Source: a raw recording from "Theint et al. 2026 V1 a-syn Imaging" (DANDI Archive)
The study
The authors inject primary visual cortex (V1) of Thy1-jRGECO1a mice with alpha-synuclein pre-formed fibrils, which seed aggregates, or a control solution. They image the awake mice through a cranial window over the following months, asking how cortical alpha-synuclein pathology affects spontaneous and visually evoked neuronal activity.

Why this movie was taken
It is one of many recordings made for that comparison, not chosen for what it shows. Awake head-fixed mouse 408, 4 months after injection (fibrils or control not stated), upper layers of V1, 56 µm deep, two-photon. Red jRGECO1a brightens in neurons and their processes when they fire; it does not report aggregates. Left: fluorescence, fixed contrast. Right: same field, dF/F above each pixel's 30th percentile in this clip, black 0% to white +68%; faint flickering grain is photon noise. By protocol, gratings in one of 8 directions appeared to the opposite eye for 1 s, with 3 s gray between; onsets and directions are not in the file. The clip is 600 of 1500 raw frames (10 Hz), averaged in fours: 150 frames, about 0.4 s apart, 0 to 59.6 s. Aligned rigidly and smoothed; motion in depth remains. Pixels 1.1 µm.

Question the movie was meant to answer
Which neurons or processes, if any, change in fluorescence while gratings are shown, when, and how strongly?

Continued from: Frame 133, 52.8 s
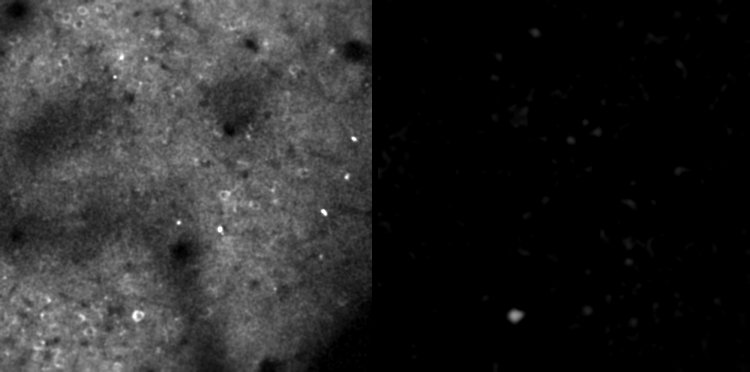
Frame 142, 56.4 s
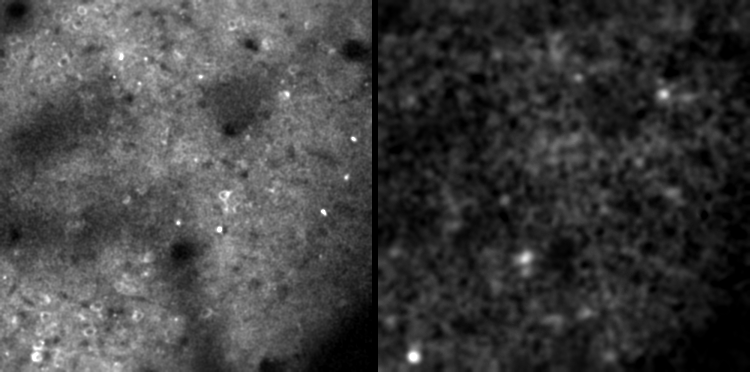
V1 passes its activity from one small group of neurons to another, then ends in a joint rise with broad neuropil involvement. The soma at the lower-left cluster's right edge is near baseline by 53.2 s. A body left of the lower vessel then reaches near the +68% ceiling, with a short process, and fades gradually to 54.0 s, so it probably kept firing. An upper-field soma is raised at 53.6 s, and a soma touching the large vessel shadow joins at 54.0 s; all have largely faded by 54.4 s. A far-left soma rises at 54.8 s and a right-of-centre one peaks at 55.2 s.

At 55.6 s the elongated mid-field cell reaches about the ceiling while the neuropil is nearly quiet. Its surroundings do not change, so this is its clearest own burst; it is only weakly raised by 56.0 s.

The far lower-left soma and the soma right of the large shadow rise at 56.0 s and strengthen at 56.4 s, favouring continued spiking in both. The body left of the lower vessel fires again. The neuropil fluctuates weakly from 54.4 s, dips at 55.6 s and jumps to about +12% at 56.4 s, so shared input probably arrives abruptly rather than building. No grating response can be assigned to this event.

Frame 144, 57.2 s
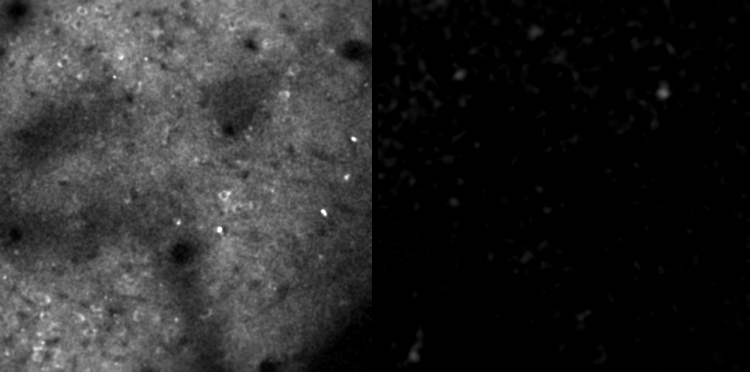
V1's joint rise hands over to one new strongly active neuron, then the field falls nearly silent. At 56.8 s an upper-left soma jumps to the +68% ceiling with a short tapering process, probably a proximal dendrite sharing its calcium rise. Its neighbours change little, favouring a spike burst. The soma right of the large vessel shadow stays strongly raised, while the far lower-left soma weakens and cells just above it become moderately active. The body left of the lower vessel fades before the neuropil does, so it probably fired only briefly.

By 57.2 s most neuropil has dropped to or below baseline in one step, from about +9% to -5%. Shared input ending is enough to explain this, because the indicator halves in 0.1 to 0.2 s (PMC6181368); small depth motion may add to it. The upper-left, vessel-side and far lower-left somata keep weak signals, consistent with calcium still being cleared or a few last spikes. No grating response can be assigned to this event.

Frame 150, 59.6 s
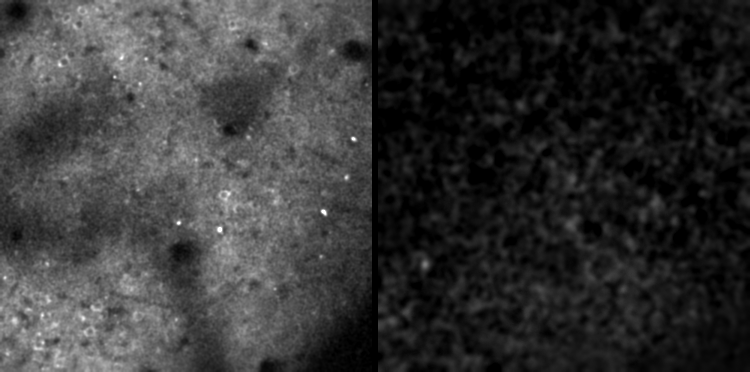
V1 falls almost completely silent, then ends the clip with a weak neuropil rise and few active neurons. The vessel-side and far lower-left somata fade by 57.6 s. At 58.0 s only a small upper-left body is weakly raised against a field otherwise at baseline, which favours its own firing. The neuropil returns patchily at 58.4 s, favours the lower half at 58.8 s, covers the field by 59.2 s and weakens by 59.6 s, as growing and then fading shared input would do. A body at the large vessel shadow's edge rises to about +30% at 58.8 s and +44% at 59.2 s beside unchanged surroundings, so spiking is the better reading. By 59.6 s mainly a small cell above the lower-left cluster stands out.

Most activity across the clip is brief, irregular single-neuron firing. The exception is a small group, including an upper-left soma, an upper-field body and the curved process beside the upper-right vessel, whose rises fall on nearly every 4 s period. The upper-field body is raised on all fifteen. Without onset times its delay and tuning stay unknown, but the match to the grating cycle makes these responses probably visually driven.

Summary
V1 neurons in this awake mouse fire mostly in brief, sparse bursts. Spikes admit calcium and jRGECO1a brightens; in Thy1-jRGECO1a V1 it halves within 0.1 to 0.2 s (PMC6181368), so signals lasting several 0.4 s steps imply continued spiking. Most cells take turns irregularly: a far lower-left soma at 24.0 to 24.4 s, a vessel-side soma alone at 49.6 s, the elongated mid-field cell at 55.6 s. Against this, an upper-left soma, an upper-field body and a curved process fire in step with a 4.0 s period. Joint events with raised neuropil come on top, the largest at 28.8 and 34.0 s (neuropil about +28% and +26%), others at 0.8, 13.6, 30.0 and 44.8 s. Near silence often follows within one step, which fast clearance after shared input ends can explain. Resting outlines hold through these steps, so depth motion is probably a minor contributor. The clip ends nearly quiet, with no clear overall trend.

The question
Largely. Many somata and a few probable dendrites change, the strongest past the +68% display ceiling; neuropil moves between about -13% and +28%. Three sites repeat with the protocol's 4 s cycle. The upper-left soma rises by about 40 to 95% on every cycle from 0 to 36 s, is weak or absent at 40 and 44 s, returns at 48 s and is weak or absent after that. The curved process joins on most cycles, and the upper-field body is raised on all fifteen. No active site did this in a black-screen clip of the same mouse, while a few did in other grating clips. These are therefore probably grating responses, though a movement or arousal reaction to each grating is not excluded. The neuropil follows the cycle only weakly here (about 7% of its variance), against about 30% in the same mouse 20 µm deeper. Onset delay and direction tuning cannot be read. Most other firing is not visibly locked. One mouse of unstated treatment cannot show an alpha-synuclein effect.

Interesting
1. The cycle-following soma, body and process respond on nearly every trial, although eight directions were shown. They may be broadly tuned, or signal stimulus onset or offset rather than direction. The rhythm is fairly certain, its meaning is not. Test: align to recorded onsets and directions, and add a blank-screen condition with pupil and running measured.

2. Two neighbouring somata right of the large vessel shadow rarely fire together: of 31 and 27 active steps they share 3 (about 6 expected), and their signals are weakly anti-correlated (about -0.24, lower than any time-shifted pairing). They may differ in tuning or inhibit each other indirectly. Separate firing is fairly certain in this clip, its cause unknown. Test: compare tuning and correlations over the full recording.

3. Several compact bodies about 5 to 7 µm wide stay very bright with little dF/F. jRGECO1a accumulates in lysosomes in these mice (PMC6181368), and such spots are bright at rest and respond less (PMC4846379), so trapped indicator is the leading guess; unhealthy neurons or autofluorescent deposits remain possible. Test: spectral imaging, then registered histology for LAMP-1, lipofuscin and phosphorylated alpha-synuclein, in fibril and control mice.

